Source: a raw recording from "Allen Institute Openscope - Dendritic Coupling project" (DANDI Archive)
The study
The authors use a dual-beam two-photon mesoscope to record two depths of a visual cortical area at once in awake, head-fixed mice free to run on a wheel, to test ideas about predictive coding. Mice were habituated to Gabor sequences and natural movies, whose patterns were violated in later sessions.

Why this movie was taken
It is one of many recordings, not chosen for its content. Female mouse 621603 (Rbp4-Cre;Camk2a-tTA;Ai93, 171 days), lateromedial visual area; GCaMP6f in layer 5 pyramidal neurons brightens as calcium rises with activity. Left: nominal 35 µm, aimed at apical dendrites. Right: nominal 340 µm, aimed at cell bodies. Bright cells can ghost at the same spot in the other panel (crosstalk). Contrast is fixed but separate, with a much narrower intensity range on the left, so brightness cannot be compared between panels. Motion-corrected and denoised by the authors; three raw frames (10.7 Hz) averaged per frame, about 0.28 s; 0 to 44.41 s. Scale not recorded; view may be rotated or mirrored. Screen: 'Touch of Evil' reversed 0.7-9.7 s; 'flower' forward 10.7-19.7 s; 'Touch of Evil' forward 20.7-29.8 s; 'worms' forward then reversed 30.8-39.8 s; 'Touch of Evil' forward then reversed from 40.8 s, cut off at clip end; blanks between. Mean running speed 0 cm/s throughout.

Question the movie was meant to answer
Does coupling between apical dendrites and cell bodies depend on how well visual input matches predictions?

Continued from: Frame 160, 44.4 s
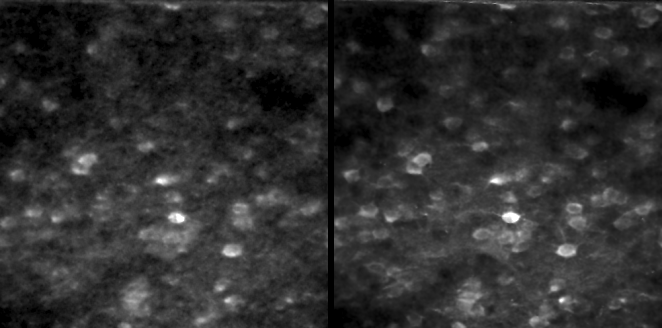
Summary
Layer 5 pyramidal neurons combine feedforward drive near the soma with feedback to the apical tuft; in other work, coincidence of the two can trigger dendritic calcium spikes and bursts. Here, GCaMP6f shows sparse, staggered somatic firing while the mouse stays still. One neuron clears a burst from 0 to about 2.5 s and bursts again at 44.1 s. Others fire repeatedly under different movies: one soma at 7.5 s (reversed 'Touch of Evil'), 16.2 s ('flower') and 20.7-21.2 s (around forward 'Touch of Evil'). 'Flower' brings a relay of short bursts (11.2-16.2 s), then near silence by 17.3 s. About six cells rise together at 21.8 s, and a group seen at 14.2-14.5 s recurs at 24.0 s. During 'worms', cells fire at 31.6-34.1 and 35.2-36.9 s, and another group at 43.0-43.3 s. Diffuse deep-plane signal rises within about a second of four of five movie starts, but not at 40.8 s. Most bursts fade within about two seconds, consistent with calcium clearance. Firing also occurs in blanks, at 10.1 and 29.9-30.2 s.

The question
This movie does not answer the question. Measuring coupling needs independent tuft and soma signals, but the superficial panel is nearly a copy of the deep one: their average images correlate at 0.99, with superficial changes about 9% as large, whereas four other recordings of the dataset, including two from this mouse, correlate at only 0.2-0.5. That points to crosstalk. No activity clearly belongs to tufts, and no tuft is traced to its parent soma. In primary visual cortex, tuft and soma were strongly coupled whether or not gratings were shown or the mouse ran [PMC6974354], but gratings and darkness do not test prediction. Somatic firing here shows no consistent effect of playback direction. The diffuse rise at 35.5-35.8 s follows the probable reversal of 'worms', yet similar rises at 24.0 and 27.1 s follow no listed change, and the first somatic rise at 35.2 s is probably too early. Each condition appears only once or twice.

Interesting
1. The elongated neuron, a ring-shaped neighbour and a distant thin process with its hazy soma light together at 14.2-14.5 s ('flower') and again at 24.0 s ('Touch of Evil'); at 38.0 s the process and its soma fire without the other two. Another separated pair is co-active at 6.1 and 16.2-16.5 s. Five distant pairs shared at least two onsets, against about one expected from shuffled timing. Recurring ensembles with common input could explain this, but so could shared swings in network state. Confidence is moderate that the co-activity recurs, low on cause. Longer recordings, then holographic stimulation of one member, would test it.

2. Two somata begin rising in the blank just before a movie, at 20.4 and 40.5 s. Habituated mice might anticipate onset, but spontaneous firing is equally plausible. Confidence in the timing is fair, in anticipation low. Randomizing blank durations and comparing naive mice over many trials would test it.

3. Three somata stay bright throughout yet also burst: the elongated one (14.5 and 24.0 s), the one with a compact core (14.5-14.8 and 15.6 s) and the large one (27.1 s). Raised resting calcium, high expression or overlapping cells could explain the baseline. I am fairly sure of the persistence, not its cause. Calcium lifetime imaging, an expression marker and a z-stack would separate these.

